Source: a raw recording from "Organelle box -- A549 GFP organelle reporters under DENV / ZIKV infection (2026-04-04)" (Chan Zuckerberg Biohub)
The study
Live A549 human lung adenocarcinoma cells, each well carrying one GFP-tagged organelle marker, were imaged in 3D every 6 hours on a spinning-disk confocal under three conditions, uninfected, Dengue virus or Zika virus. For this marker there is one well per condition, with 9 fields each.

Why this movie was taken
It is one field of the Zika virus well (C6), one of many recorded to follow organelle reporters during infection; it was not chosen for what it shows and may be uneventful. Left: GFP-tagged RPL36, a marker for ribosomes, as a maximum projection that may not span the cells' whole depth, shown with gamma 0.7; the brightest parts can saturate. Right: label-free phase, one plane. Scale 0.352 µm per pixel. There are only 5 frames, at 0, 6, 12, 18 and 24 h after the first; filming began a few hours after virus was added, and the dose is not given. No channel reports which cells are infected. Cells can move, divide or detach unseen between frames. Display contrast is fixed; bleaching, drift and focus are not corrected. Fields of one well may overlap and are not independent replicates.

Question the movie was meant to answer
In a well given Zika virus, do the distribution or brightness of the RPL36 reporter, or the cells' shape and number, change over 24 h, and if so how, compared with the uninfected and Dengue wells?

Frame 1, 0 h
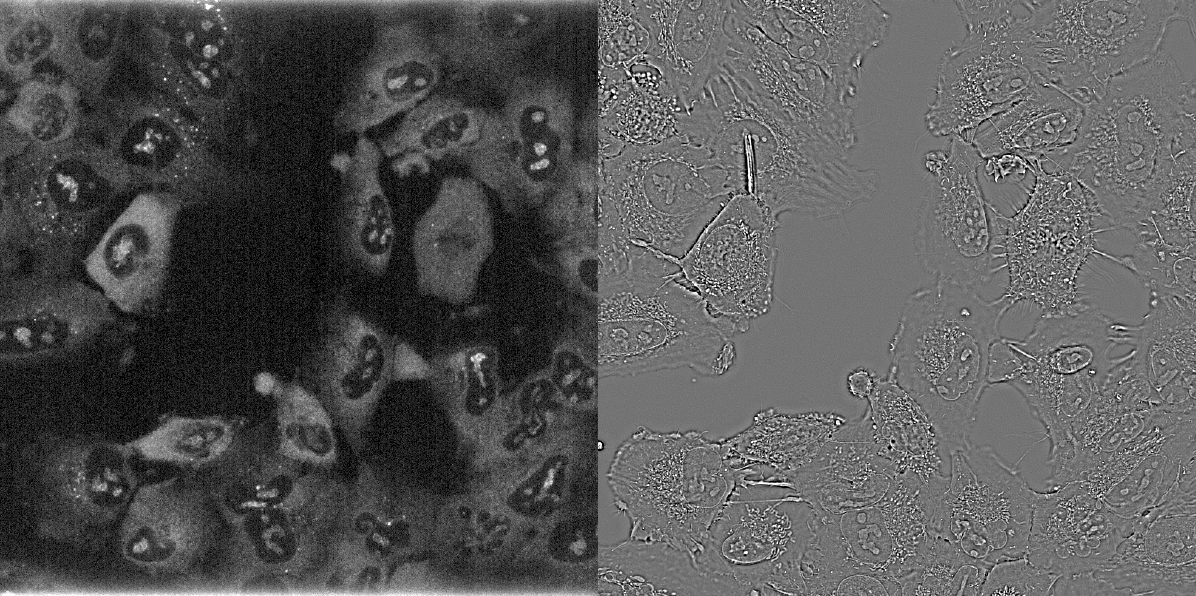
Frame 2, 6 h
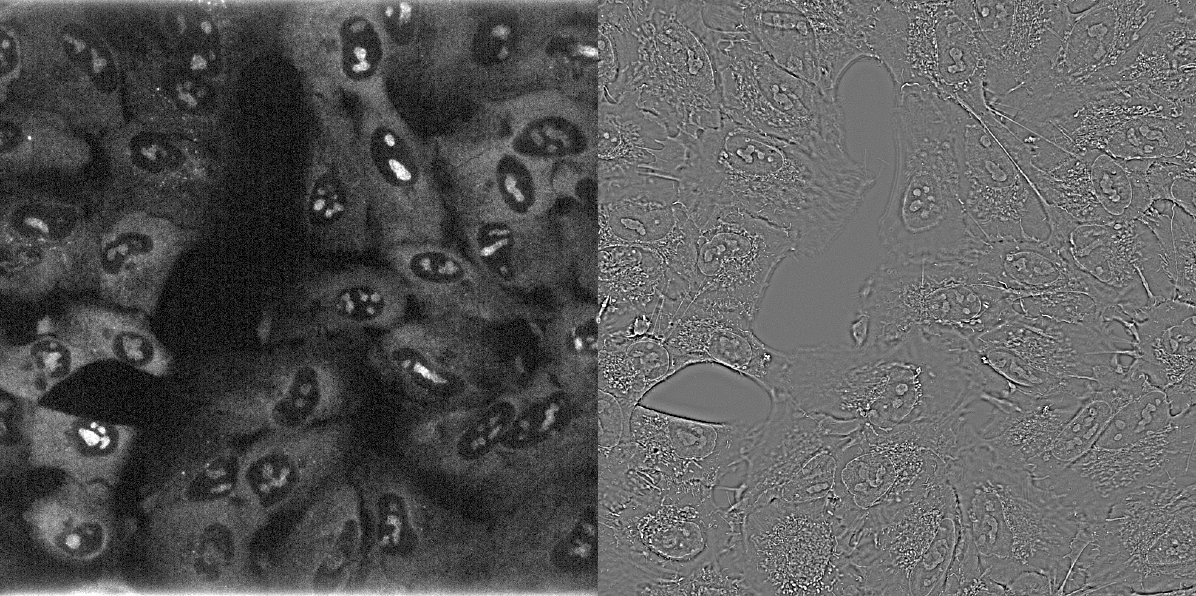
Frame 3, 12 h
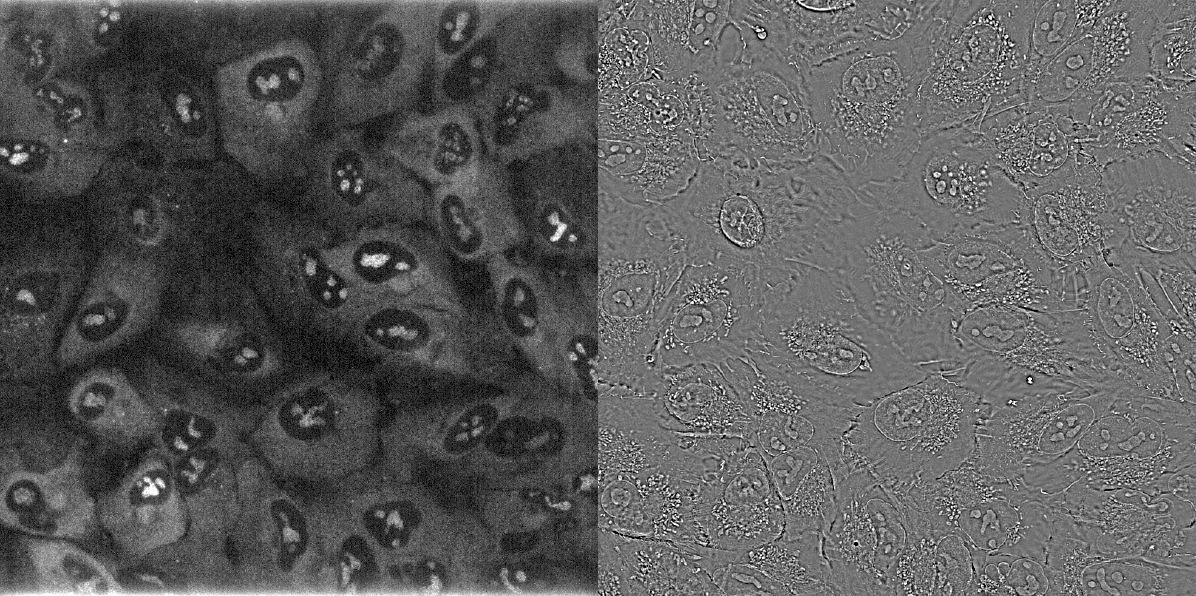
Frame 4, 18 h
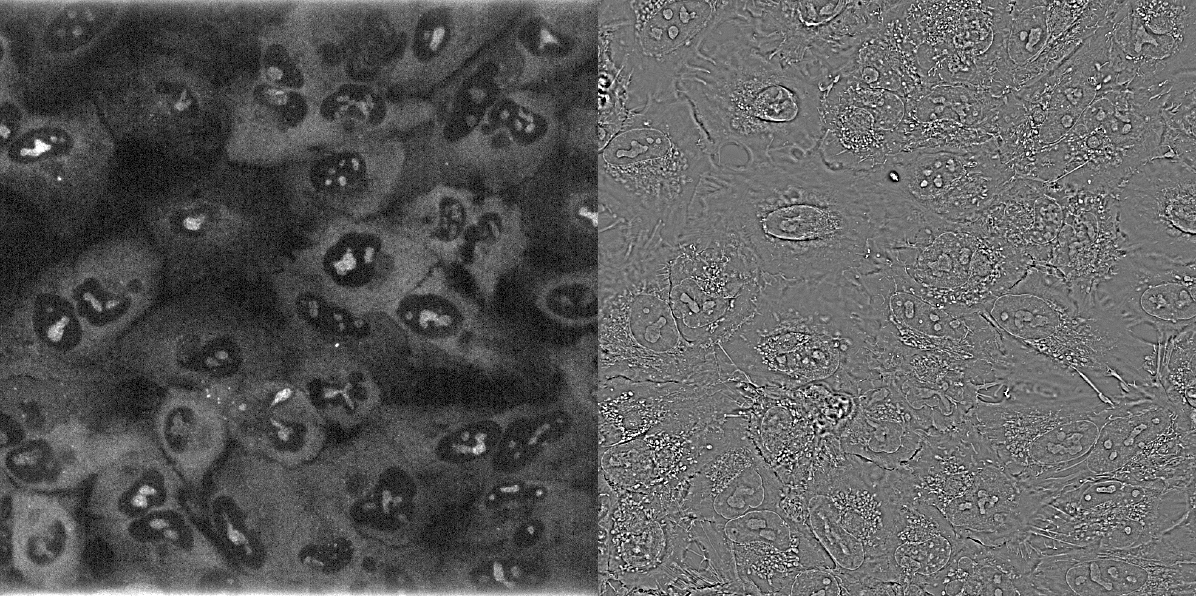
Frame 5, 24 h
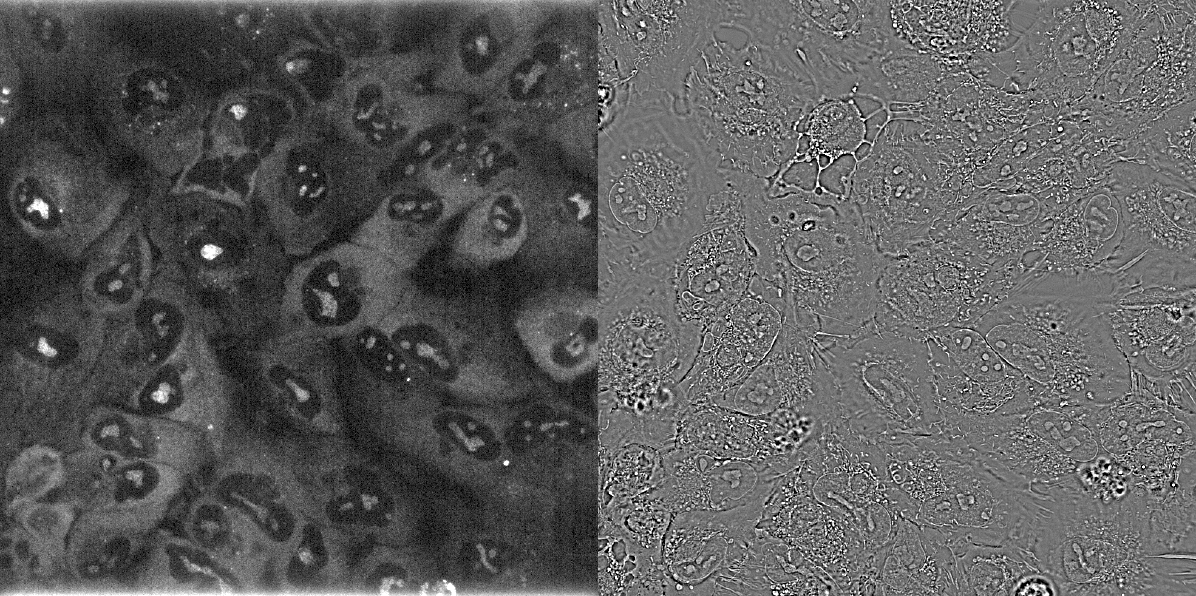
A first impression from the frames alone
One cell ringed by large, RPL36-poor polygonal compartments while keeping a nucleus with a nucleolus. Seen: at 24 h sharp strands in phase outline several angular spaces around a granular cell body. The same spaces are low in GFP-RPL36, and no comparable cell is visible in the earlier frames. The adjacent apparent nucleus still has a bright nucleolus. Earlier notes found the spaces brighter than bare gaps. Inference: giant vacuoles, possibly swollen ER (Zika-linked vacuolisation is described in other work), with cytoplasm squeezed into strands between them. Alternatively, the cell is contracting and leaves retraction fibres around gaps, with thin neighbours above or below. A persisting nucleolus would mean the cytoplasm fails before ribosome assembly does.

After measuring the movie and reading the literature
Giant vacuole-like spaces ring cells in a Zika-treated well
After a day in a well given Zika virus, three lung cancer cells in two fields are ringed by large clear spaces that hold little ribosome marker while their nucleoli stay bright; this resembles the swelling Zika is already known to cause, but neither infection nor enclosure of the spaces could be tested.

What could not be tested comes first. No z-stack, membrane marker or infection marker is available here, so neither enclosure of the spaces, their origin nor infection of these cells is shown.

The reader's cell is real. At 24 h a granular body and nucleus are surrounded by about eight clear compartments with sharp walls in phase. They are poor in RPL36-GFP: grey 40-53 against 93 in the cell's own cytoplasm. Nothing like it is seen in this field at 0-18 h. Phase is a single plane and shows the same outlines, so the maximum projection did not create them; it does prevent reading depth from GFP.

Vacuoles, or gaps left by shrinkage? A second Zika field has two cells of the same type at 24 h, one with a foam of small and large closed compartments round its nucleus. True retraction, in that field at 12 h and in the Dengue field at 24 h, shows open dark spaces with fine straight fibres. The main cell's lower rim (91.5) matches its body and exceeds the cytoplasm beneath (53-56), so probably belongs to it. Against this, its left rim (72.5) is close to its neighbours (67-81), and the spaces are no dimmer or brighter than other flat areas of the frame. They do exceed 8 of 11 open-gap discs (25-31), though one narrow gap reached 39. I put vacuoles at about 75%, lower for this cell than for the foamy one.

The count is 3 cells in 2 of 3 Zika fields, and 0 in two uninfected and one Dengue field, by eye and not blind. The third Zika field was equivocal. An automatic count depended on its threshold: at a strict setting the main cell is missed and the Dengue field gives two hits. One well per condition and possibly overlapping fields mean that cause is untested.

Nucleolar signal persists in all three: 91st percentile of bright blobs in its frame for the main cell, 31st-38th and 85th for the others. It is not raised consistently, and it does not measure ribosome production. The reader's step that cytoplasm fails before ribosome assembly does not follow.

The record has no paper. The nearest work opened, a review (PMC6971992), describes extensive ER-derived vacuoles in Zika-infected cells; the original (PMC5470047) could not be opened. What remains new is small: the ribosome-marker view in three cells, with nucleoli kept, unlike neural cells (PMC5709411). Deciding test: the archive's z-stacks, all 27 fields counted blind, plus the NCLN reporter.

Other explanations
Contraction leaving gaps bridged by fibres over thin neighbours: about 20% for the main cell. For: polygonal outlines, upper-right fibres, space GFP equal to thin cytoplasm, side rims no brighter than neighbours. Against: lower rim, and the foam in a ZIKV_6 cell. It is less likely for that ZIKV_6 cell. 
Vacuoles of non-ER origin (endolysosomal, macropinocytic): about 30% of the vacuole case; a ribosome marker cannot separate these. 
Vacuolation from culture stress or a well effect, not virus: about 15%. Against: 0 of 3 non-Zika fields, weak with one well each. 
Display or projection artefact as the whole cause: under 3%, as phase (one plane, unprojected) and GFP show the same outlines. Projection does affect the GFP depth reading. 
'Cytoplasm fails before ribosome assembly': not supported. A persisting nucleolar signal does not measure ribosome production, and the remaining cytoplasm is still RPL36-rich (92.7).

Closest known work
Nearest opened: PMC6971992 (review, read by passages). It says time-lapse and electron microscopy (of Monel 2017) showed extensive ER-derived vacuoles in Zika-infected cells, ending in paraptosis-like death. Same: large vacuoles, Zika, live imaging. Differs: no ribosome reporter in the passages read. 
PMC5470047 (Monel 2017, EMBO J): tried, not in the open collection; known only through citing papers. 
PMC9555206 (read by passages): attributes the effect to HeLa, foreskin fibroblasts and astrocytes; shows vacuoles in neural progenitors. Differs: cell type. 
PMC7508361 (read by passages): Zika-infected myoblasts, caspase-independent, paraptosis-like vacuolation. Differs: cell type, 48 h, electron microscopy. 
PMC7697661 (read by passages): vacuoles in Zika-infected neural progenitors, some called autophagic. 
PMC13288479 (read by passages): in Zika-infected A549 cells replication vesicles cluster on one side of the nucleus; possible counterpart of the round granular body. No vacuole passage was found with the words searched. 
PMC5709411 (read by passages): Zika disrupts nucleoli in neural cells; differs from the bright nucleoli here, other cell type. 
PMC8265652 (read by passages): Zika in A549 is cytopathic; no vacuole passage found. 
Left as new: only the RPL36 view, with marker-poor spaces and bright nucleoli in 3 A549 cells.

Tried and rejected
First enclosed-compartment detector returned zero everywhere, including the positive cell, so it was discarded. 
Ridge-based version, threshold 14, GFP-poor closed compartments at 24 h: 3 (main), 6 (ZIKV_6), 2 (ZIKV_4), 0 and 1 (uninfected), 1 (Dengue); not all hits are vacuoles. At 10: 6, 6, 7 against 0, 1, 4. At 18: 0, 5, 0 against 0, 0, 2, so the main cell is lost and Dengue exceeds it. At 10 earlier Zika frames score too (up to 5). The middle threshold is not privileged, so this count is not used as proof. 
GFP level of the spaces as proof of enclosure: rejected, as flat areas of the same frame are as dim. 
Tracking back: a cell near x 250, y 120 at 18 h has a similar granular body beside its nucleus, identity unproven; so 'within 6 h' is not claimed for a tracked cell. 
All cell counts were by eye and not blind.

